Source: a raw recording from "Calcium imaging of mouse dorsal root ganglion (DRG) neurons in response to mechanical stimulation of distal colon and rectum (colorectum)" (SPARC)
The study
The authors image dorsal root ganglia (DRGs) still connected to the colorectum ex vivo, to characterize colorectal sensory neurons' responses to mechanical and chemical stimuli and map where these neurons lie.

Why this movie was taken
It is one of many recordings made to survey ganglia, stimuli and mice, and was not chosen for what it shows. It films the L6 DRG of mouse 20200515 (male, 23.8 weeks, saline group). VGLUT2 sensory neurons express GCaMP6f, brighter when calcium rises; widefield. The stimulus, read from the file name, is probably graded colorectal distension (15 to 60 mmHg steps); onset times are not recorded. Only a small share of a ganglion's neurons serve the colon. Top: fluorescence as deposited, reduced in size. Bottom: same field, aligned, each spot's rise over baseline relative to its surroundings (black none, white 5%), lightly smoothed in space and time. It hides field-wide changes; focus shifts, movement or drifting debris can light it up, and rings or crescents during tissue shifts are probably dust. 175 frames, about 35 s (timed from this mouse's other recordings); one frame in 12 kept, so brief events may be missed. Scale not recorded.

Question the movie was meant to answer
Do any neurons in this ganglion change their calcium signal during the recording, and if so, where, when and for how long?

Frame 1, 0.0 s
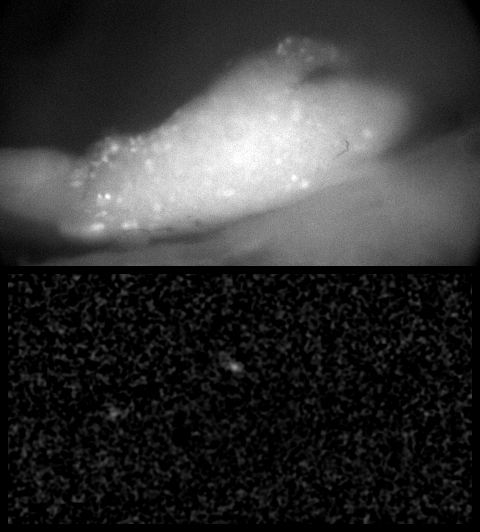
This L6 ganglion houses the cell bodies of sensory neurons, each with one branch to the periphery and another to the spinal cord. In mice, L6 colorectal afferents run mainly in the pelvic nerve. Stretch of the gut wall opens mechanosensitive channels in their endings, and the resulting spikes travel toward the cord and can also invade the soma, where voltage-gated channels admit calcium. GCaMP6f in VGLUT2 (glutamatergic) neurons reports that entry. Graded distension, the probable stimulus, would test which somata are driven and at what pressure, though most neurons here serve other targets and should stay silent.

At the start, the ganglion is largely at rest. Bright somata crowd the end tapering into a nerve or root, with others scattered along the body. Their steady brightness probably reflects indicator level, resting calcium or a superficial position, not firing by itself. Only two places stand above baseline: a compact spot near the upper margin of the mid-ganglion, with no distinct soma beneath it, and a fainter one within the crowded cluster. They may be neurons already active, spontaneously or after earlier stimulation, but drifting debris or a focus shift could look alike. Their time course should help decide.

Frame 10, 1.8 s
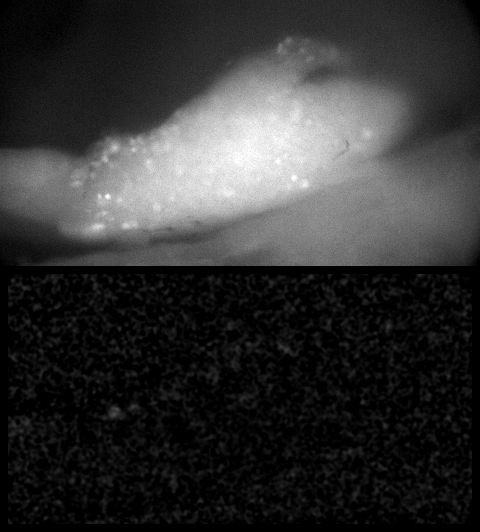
The ganglion stays mostly quiet, with no sign of a population of afferents being recruited together. The mid-ganglion signal has proved short-lived: a second spot appeared just above it by about 0.6 s, and both had sunk to background by about 1.8 s. GCaMP6f in a soma can fall this quickly once a brief burst ends and calcium is pumped out or buffered. The ganglion does not measurably move during this time, so a tissue shift is an unlikely cause; but with no distinct soma beneath either spot, drifting debris remains possible.

The clustered spot is a better candidate. It stays in place throughout and coincides with a bright soma, and a fainter neighbour, also over somata, joins it from about 1.6 s. Sustained low-rate firing would hold somatic calcium slightly raised like this. Both signals are weak, however, and early bleaching or a light change could contribute. Nothing yet ties either to distension, whose onset is unknown.

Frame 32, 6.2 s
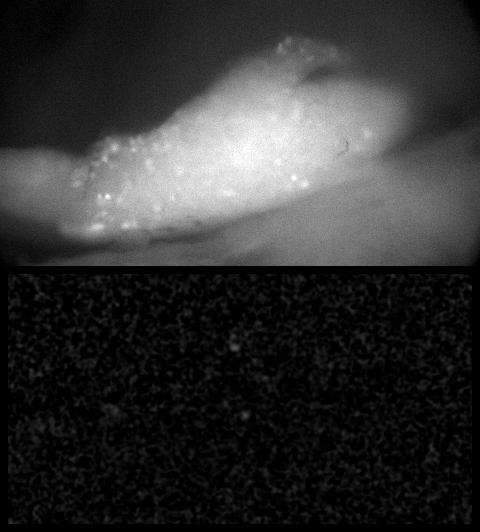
A single neuron near the upper margin of the mid-ganglion is probably firing in repeated bursts. The upper of the two early spots, the one that appeared by about 0.6 s, returns at about 2.4 s, dims by 4.0 s, climbs to its strongest level yet at about 5.2 s, roughly 10% above its surroundings, and drops about halfway back by 6.2 s. The spot present at 0.0 s is a separate place and stays silent. Spikes invading the soma would admit calcium with each burst, and clearance would lower GCaMP6f between them. Because the signal returns to one compact place in a ganglion that is not moving, debris or a shift is now less likely. With no distinct soma there, the cell may lie deep or rest dim.

Other activity is sparse: a second spot farther along the same margin shows briefly around 3.2 s, and a weak one in the central ganglion persists to 6.2 s. The clustered candidate stays faintly raised while slowly weakening, which fits either low-rate firing winding down or slight bleaching. Spontaneous discharge could drive the bursts; nothing yet links them to a pressure step.

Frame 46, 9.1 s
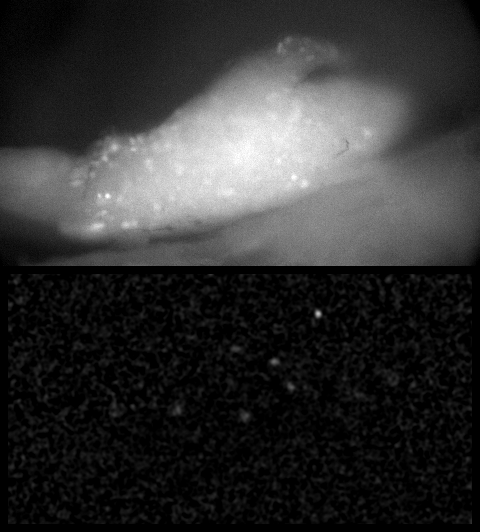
Several neurons become active within about a second, the first hint of a shared drive. After a quiet stretch, the bursting upper-margin neuron rises again at about 8.0 s, peaks near 8.6 s and is fading by 9.1 s. At 8.6 s a second cell deeper in the ganglion joins it, and a signal starts in the small lobe of somata above the main body, becoming the strongest so far by 9.1 s. Weaker spots then appear beside the second cell and toward the crowded cluster. The central spot stays on throughout, as sustained low-rate firing could produce.

The whole ganglion also begins to shift, by a small fraction of a soma's width, from about 8.1 s, just before the new signals. Filling of the attached colorectum would tug on the nerve and drive its afferents together, so this may be the first mechanical event, though no pressure trace proves it. Movement alone explains the compact signals poorly: the resting bright somata barely change contrast while the lobe cell gains roughly 10%. The burster's recurrence every 2–3 s began before the shift, so it is probably spontaneous.

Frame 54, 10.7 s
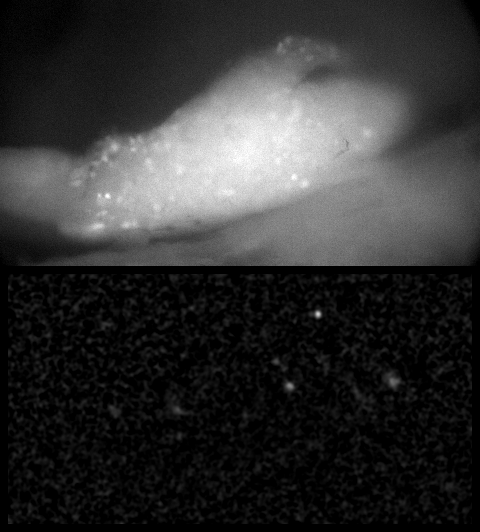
The shared activation is splitting into neurons that keep their calcium up and neurons that let it fall. The cell in the small upper lobe stays raised through 10.7 s. With no steady decline over about 1.5 s, calcium is probably still entering with continued spiking, not just clearing slowly. The cell beside the second responder climbs until about 10.1 s and then holds, whereas the second responder itself stays up to 10.1 s and is nearly gone by 10.7 s. The central spot dips too, and the upper-margin burster goes quiet from 9.3 s.

Slowly and rapidly adapting afferents under a held stretch would diverge like this, but so would independent spontaneous discharges. The ganglion meanwhile stays displaced at a nearly constant position, so these opposite trends do not follow its movement. A new signal growing at the blunt far end from 9.3 s is less convincing: it is broad and irregular, lacks a clear soma, and may come from tissue movement near the ganglion's edge.

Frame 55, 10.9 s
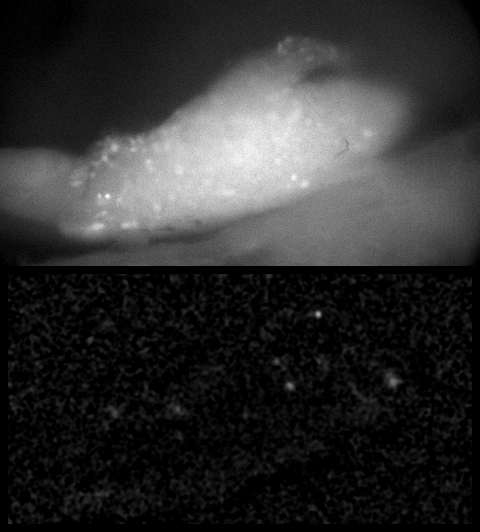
The first shared activation may be starting to end. The cell in the small upper lobe dips from about 12% to 9% above its surroundings, while the sustained cell deeper in the ganglion stays close to its previous level. One step this small could be a gap between spikes or noise. The weak signals toward the crowded cluster persist, while the upper-margin burster remains near background, so the split between sustained and transient responders still stands.

In the same 0.2 s the ganglion moves most of the way back toward its original position, and the whole field abruptly loses a similar amount of light everywhere: about 5% on the ganglion but a quarter in the dark background. That pattern reflects a change in stray light or position, not neurons falling silent, and it accounts for the faint haze in the map. Release of tension on the attached nerve could move the ganglion this way, and afferents would then be expected to quieten. The irregular signal at the blunt end persists without a clear soma, so it remains doubtful.

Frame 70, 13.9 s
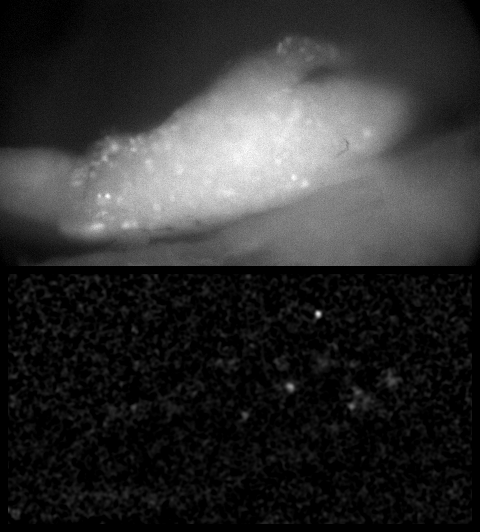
The same few signals have switched off and come back in nearly the same order, so a shared, repeating drive now explains them better than independent firing. The lobe cell and the sustained deeper cell fell almost to background by 11.3 s, so the dip I called inconclusive was the start of their fall. A new spot at the upper margin, nearer the edge than the burster, then appeared at 12.5 s with the second responder, which lingered to 13.3 s. The deeper cell and the lobe cell rose from 12.9 s and are strong at 13.9 s. The central spot also returned, weakly, from 11.7 s.

The ganglion shifted again from about 12.5 s, as in the first round, so a mechanical event in the attached gut is a likely common cause. Movement or focus alone explains the compact signals less well: the ganglion was already easing back from 13.5 s while the lobe cell doubled, and other bright somata changed contrast by less than 1% on average. The blunt-end signal returned in step but is broad, and remains doubtful. In this laboratory's published preparation the bath contained nifedipine, which should suppress contractions (PMC6513768), so distension is the likelier drive.

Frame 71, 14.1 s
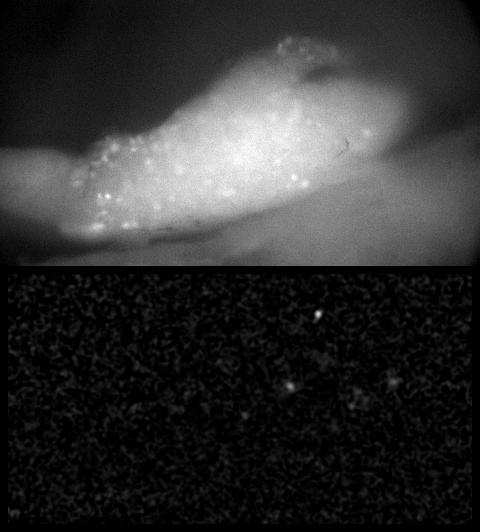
The same neurons keep their calcium raised, and no new cell is clearly recruited over this 0.2 s. The lobe cell and the sustained deeper cell are each slightly weaker than at 13.9 s, a change within flicker. A GCaMP6f signal outlasts individual spikes, so this plateau cannot tell continued firing from the start of clearance. The weak central spot also persists, and the upper-margin burster stays quiet.

The whole field brightens back toward its earlier level as the ganglion continues to ease toward its original position. This is a change in stray light rather than a gain in focus, since the contrast of the resting somata does not improve. The lobe and deeper signals barely changed through it, which modestly favours real calcium rises. The irregular blunt-end signal changes shape, and the diffuse patch near the dark surface strand weakens; neither sits on a clear soma, so tissue movement remains their likelier source.

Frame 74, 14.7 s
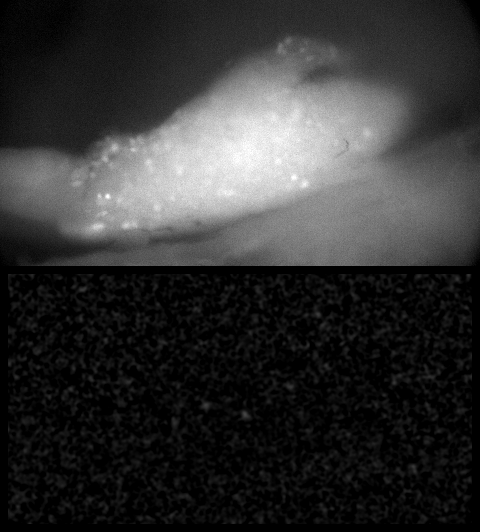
The second round of shared activation is ending: the lobe cell and the deeper cell fall almost together, from bright at 14.1 s through a clear decline at 14.5 s to near background by 14.7 s. Both neurons probably stopped firing at about the same moment, as afferents would when stretch of the gut wall is released, and GCaMP6f is following calcium clearance. This round lasted about 1.8 s, somewhat shorter than the first.

The fall is not too fast for calcium: in this kind of preparation somatic GCaMP6f separated single spikes at up to 4 per second (PMC6513768). The doubtful blunt-end signal breaks up and disappears over the same interval, and the ganglion is nearly back in its original position, so movement and firing end together. That coincidence fits a mechanical stimulus being withdrawn, but movement may still account for the broad patches. The weak central spot outlasts the others, with another faint spot toward the crowded cluster, so it is probably a separately active neuron.

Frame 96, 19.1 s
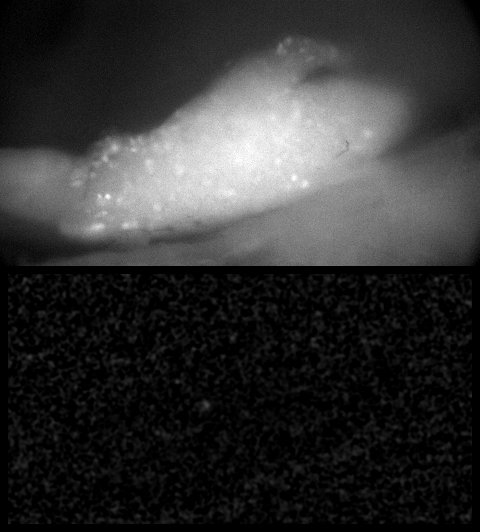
The neurons now fire separately rather than as a group. By 15.5 s a cell body on the cluster side of the mid-ganglion brightens sharply, is fading at 16.1 s and is almost at background by 16.9 s. A brief burst followed by calcium clearance would give this time course. The deeper cell that fired in both shared rounds also returns by 15.5 s, this time without the lobe cell, but declines slowly and is lost only by 19.1 s, perhaps because it kept firing at a low rate. The central spot fades after 17.7 s, while the faint spot on its cluster side persists and is nearly alone at the end.

The lobe cell stays silent and no third shared round appears by 19.1 s, so I gave too much weight to a 3–4 s repeating drive. The ganglion holds still through this interval, which favours real calcium signals with separate time courses: spontaneous firing, or a weak continuing stretch that reaches only some afferents. The weak upper-margin spot at 18.3 s is the cell nearer the edge, not the early burster, and it is gone by 19.1 s.

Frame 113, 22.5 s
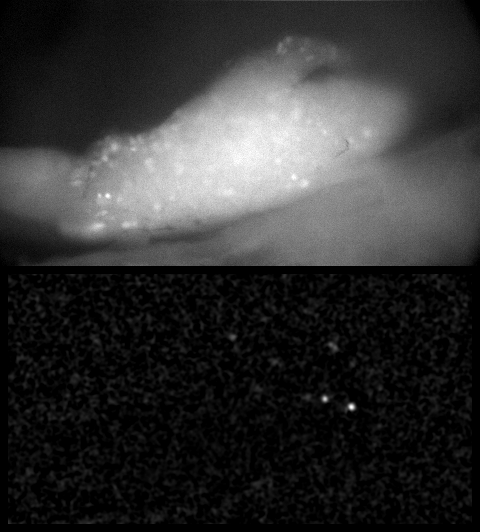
Activity shifts to the blunt-end half of the ganglion, where cells switch on in turn and follow separate courses. A small soma there rises by 19.7 s and stays up through 22.5 s, which suggests repeated spiking keeps calcium entering. The same upper-lobe cell as before climbs from about 19.3 s, is bright at 20.3–20.9 s, fading by 21.3 s and nearly gone by 21.9 s, as after a burst. Both start before the ganglion begins to shift at about 20.3 s, and the lobe cell falls while the shift is held, so movement does not explain them.

The strongest signal grows from 20.3 s to about 21.9 s and is still high. It is compact, about 10% above its surroundings, and lies against the end of a dark strand whose own darkness stays constant, so it is probably an active soma. A diffuse neighbour of the small soma fades by 22.5 s, and the upper-margin cell nearer the edge is weakly returning. Low-threshold afferents could start like this under rising pressure, with the shift a sign of the gut filling, but spontaneous firing cannot be excluded.

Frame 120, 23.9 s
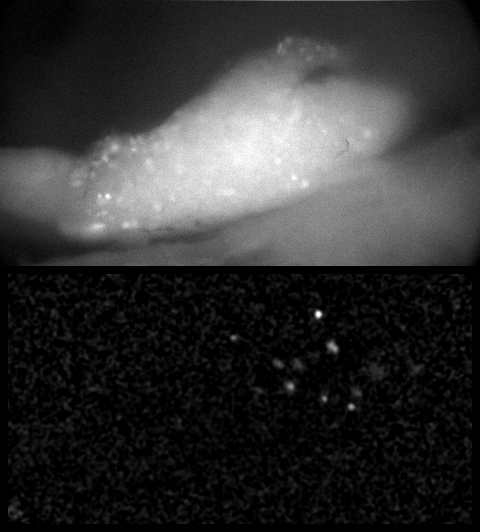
At least five signals in the upper lobe and blunt-end half now rise within about 1.2 s, the widest recruitment so far. A lobe cell leads in strength: it is faint at 22.9 s, bright by 23.3 s and stays high, as continued spiking would produce. Two weaker mid-body spots emerge from 22.7–22.9 s, a third just below them, the deeper cell of the earlier rounds, builds from 23.3 s, and the signal at the base of the lobe strengthens to 23.9 s. The upper-margin cell nearer the edge is also raised.

Meanwhile the sustained small soma and the strand-side signal fade steadily from 23.3 s, perhaps as their firing adapts and calcium clears.

The ganglion has been displaced but nearly still since about 21.5 s, so these rises are not produced by movement. Afferents meeting a rising or held gut-wall stretch could be recruited like this, the later cells having higher thresholds. Faint diffuse blunt-end patches return alongside and remain doubtful. This resembles a third shared round, so my 19.1 s note dismissed a recurring drive too readily.

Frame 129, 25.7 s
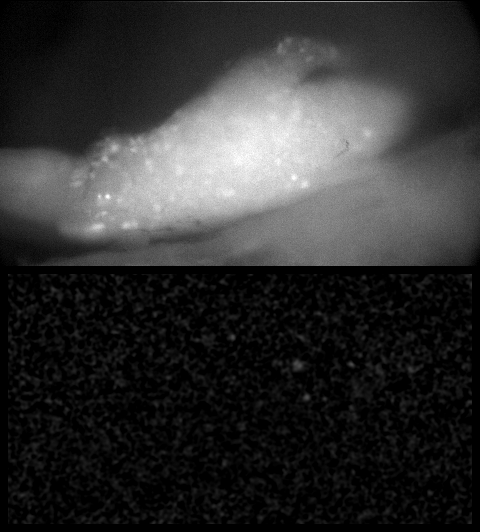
The third round of shared activation ends as the second did, with most signals collapsing together. The lobe cell stays strong to 24.1 s, is faint by 24.5 s and lost by 24.9 s; the signal at the lobe's base, most mid-body spots and the diffuse blunt-end patches fall with it. The ganglion springs back to its original position from about 23.8 s, just before the fall. Release of stretch on the gut would do both: relax the pull on the attached nerve and stop the afferents firing, after which calcium is cleared within about half a second. A fall this quick is within the range of GCaMP6f in DRG somata, and other bright somata keep their contrast, so a focus change explains it less well, except perhaps for the soma-free patches.

One mid-body spot outlasts the rest and holds a weak, steady level to 25.7 s, as low-rate firing would allow. The small soma fades more gradually, and the upper-margin cell nearer the edge stays weakly raised. These separate courses fit neurons that adapt or discharge differently after the shared drive stops. Two faint new spots at 25.7 s are too brief to judge.

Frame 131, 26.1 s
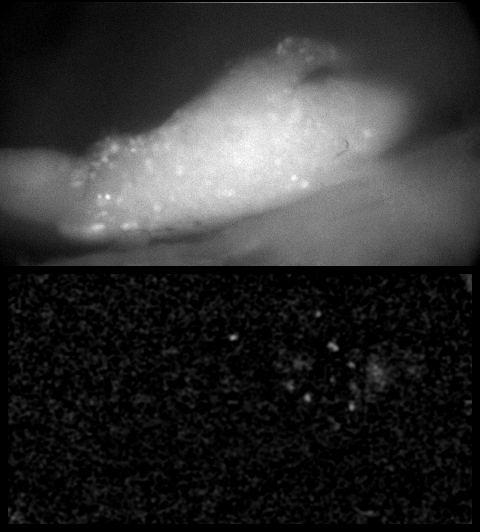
A fourth shared round of activation begins, about 3 s after the third. Two spots too brief to judge at 25.7 s, one mid-body and one toward the blunt end, persist; the mid-body one strengthens clearly by 25.9 s. The upper-margin cell nearer the edge is among the strongest signals by 26.1 s, and cells in the upper lobe and at its base follow within about 0.2 s.

The ganglion is displaced again from about 25.7 s, farther than in any earlier round, and the whole field dims. A new pressure step filling the colorectum could pull the nerve and recruit afferents this quickly, as GCaMP6f can rise within a few hundred milliseconds of a burst. The strand-side signal returns as a compact spot, while the broad blunt-end patch and the lit corner outside the ganglion come with the movement and are not evidence of neurons. The formerly steady mid-body spot weakens and spreads, which is compatible with either a separate neuron going quiet or a cell blurred by the shift.

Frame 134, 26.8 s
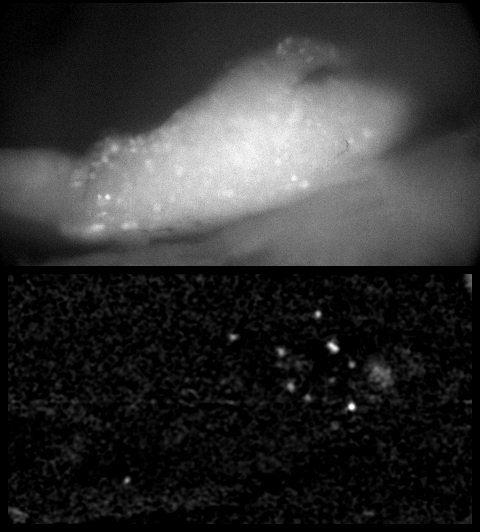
The fourth shared round strengthens, and its signals begin to diverge. The signal at the lobe's base climbs through 26.6 s and then holds; it is two-lobed, so it may be two adjoining neurons. The lobe cell peaks near 26.5 s and is slightly lower by 26.8 s. One mid-body spot strengthens from 26.4 s and another emerges beside it, as continued spiking adding calcium would produce. Meanwhile the mid-body spot that led this round stays roughly level, and the upper-margin cell nearer the edge, brief but strong at 26.5 s, is fading by 26.8 s, perhaps because its burst has ended. Such different courses fit separately firing neurons better than one shared movement.

The strongest signal is now a compact spot beside the dark strand, where a small bright body becomes visible in the raw fluorescence. The strand itself keeps the same shape and darkness, so this is probably an active soma rather than one uncovered. The diffuse blunt-end patch persists, and movement probably produces it. A weak spot in the crowded cluster, present from 26.4 s, is a possible new responder.

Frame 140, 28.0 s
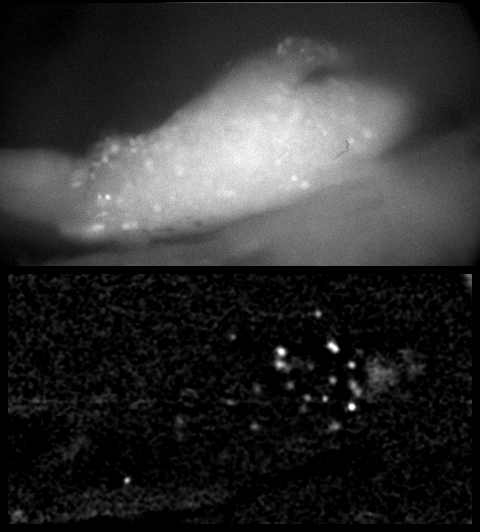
The fourth round keeps spreading, and is now the widest of the movie, passing the round at 23.9 s. A mid-body cell below the upper lobe climbs steadily until about 27.6 s and then holds, while a neighbour just beneath it grows from a diffuse trace into a compact spot. From 27.4 s weaker signals join toward the blunt end, with another in the mid-body by 27.8 s. The signals at the lobe's base and beside the dark strand stay high, and the crowded-cluster spot persists, as continued spiking would allow. Meanwhile the lobe cell dims and then holds, and the upper-margin cell nearer the edge falls back.

Mounting gut-wall tension could recruit higher-threshold afferents in this staggered way, and the ganglion's larger displacement in this round fits a stronger pull. Focus drift explains it less well: other bright somata change contrast by less than 1% on average while these cells gain 5–15%, and the strand keeps its shape. The elongated signal near the strand lacks a clear round soma and remains doubtful. The cluster spot lies beside bright shifted tissue, so it is a weaker candidate than the mid-body cells.

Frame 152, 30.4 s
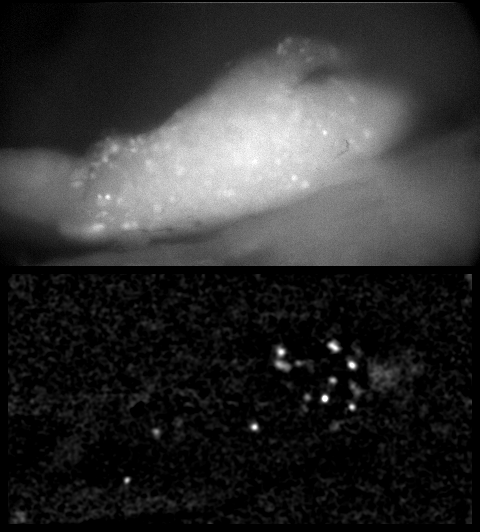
Individual neurons now stand out from the shared round, which has lasted over 4 s instead of collapsing after about 2 s like the second. Two well-separated somata, one in the mid-body and one between it and the dark strand, climb from about 27.5 s and stay high to 30.4 s, about 8% and 15% above their surroundings. Each has become a distinct bright body in the raw fluorescence, so these are among the movie's best candidates for calcium entry sustained by repeated spiking. A third, below the lobe's base, also strengthens.

Other cells decline on their own schedules. The lobe cell fades from about 29 s and is lost by 30.4 s, a spot next to the stronger riser peaks near 29.2–29.6 s then dims, and the strand-side signal weakens late. Such opposite trends in neighbours, while the steady bright somata at the lower margin barely change, argue against focus drift. The broad blunt-end patch still suggests some movement.

A weak spot emerges nearer the crowded cluster from 29.6 s. Tonic and adapting firing under a held stretch could look like this: this laboratory's published protocol used 5 s pressure steps (PMC6513768), close to this round's length.

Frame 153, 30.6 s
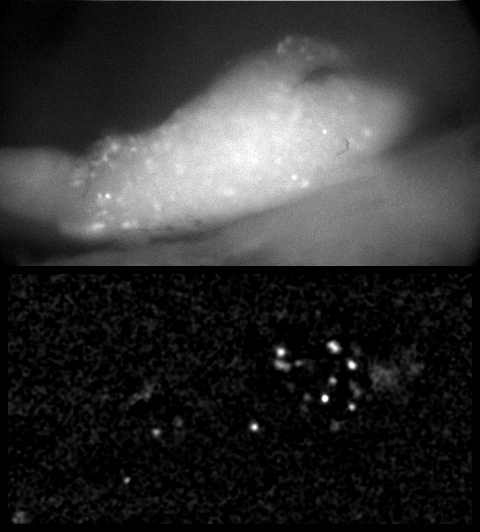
The two separate somata stay raised, and no neuron is clearly recruited over this 0.2 s. The mid-body soma is a little dimmer than at 30.4 s, about 6% rather than 8% above its surroundings, but it remains a distinct body in the raw fluorescence, and the one nearer the dark strand barely changes. Both therefore remain good candidates for sustained firing.

Between these two frames the ganglion springs most of the way back from the displacement it had held since about 25.7 s, and the field brightens by about 3%. The abrupt jump would fit a pressure step being released, nearly 5 s after this round began. The faint streak along the upper edge beside the crowded cluster comes from that movement. Most other signals have not yet had time to change, since GCaMP6f outlasts the last spikes. The spot within the crowded cluster already weakens, with the jump, so movement may have produced part of it.

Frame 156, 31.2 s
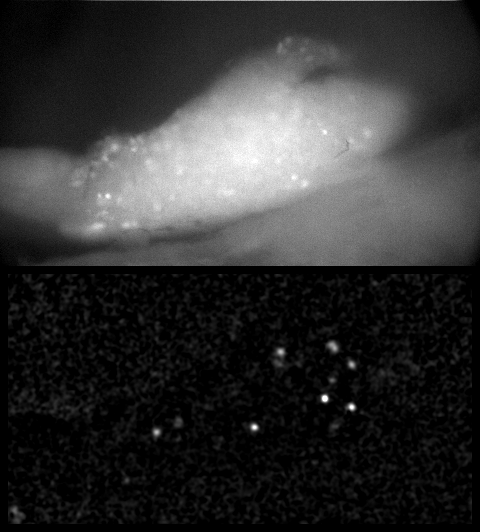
The fourth round is now subsiding, leaving a few neurons with raised calcium. From 30.8 s the two-lobed signal at the lobe's base, its neighbour toward the blunt end and the mid-body pair below the lobe dim together. They fall gradually over the half second and more after the ganglion jumped back, as calcium clearance would after a shared drive ends, whereas an effect of position should have ended with the jump. The broad blunt-end patch nearly vanishes too, and movement remains its likelier source.

The two separate somata picked out at 30.4 s, one mid-body and one nearer the dark strand, stay high, as continued spiking would allow. The spot nearer the crowded cluster also strengthens slightly while most fade, which favours a separately active neuron.

The strand-side soma, which had been declining since about 29.8 s, brightens again by 31.2 s. The strand beside it keeps its shape and darkness, so this is better explained by renewed firing than by uncovering. If a pressure step has just been released, these cells are discharging beyond it.

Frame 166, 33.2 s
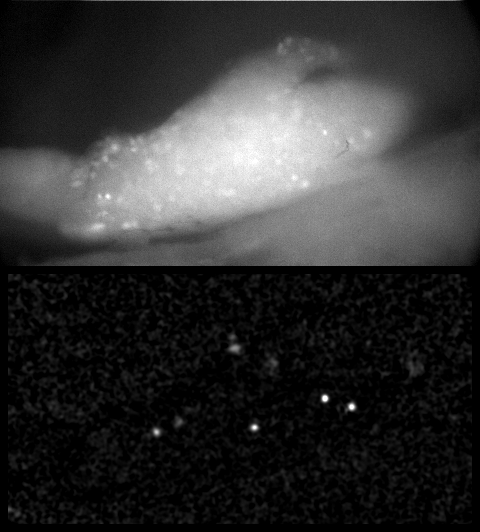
The fourth round has ended, leaving a few neurons with sustained calcium. The two-lobed signal at the lobe's base and its neighbour toward the blunt end sink to near background by about 32.2 s, while the mid-body pair blurs into one weak trace that persists. This fall takes over a second, slower than the second round's collapse, as calcium clearance after a longer bout of firing would allow. A weak patch at the blunt edge appears meanwhile and is doubtful.

The two separate somata, raised since about 29 s, hold to 33.2 s, as does the spot nearer the crowded cluster. Repeated spiking could keep calcium entering; the two somata are steady in the raw fluorescence too, so the map's ceiling is not hiding a decline. The strand-side soma strengthens by 31.6 s and then stays steady, which fits tonic firing.

From 32.8 s the early upper-margin burster returns, silent since about 9 s except for a flicker near 12 s, with the cell nearer the edge just above it, apparently independently of the sustained cells. Firing that continues after the shared round would be after-discharge or spontaneous activity.

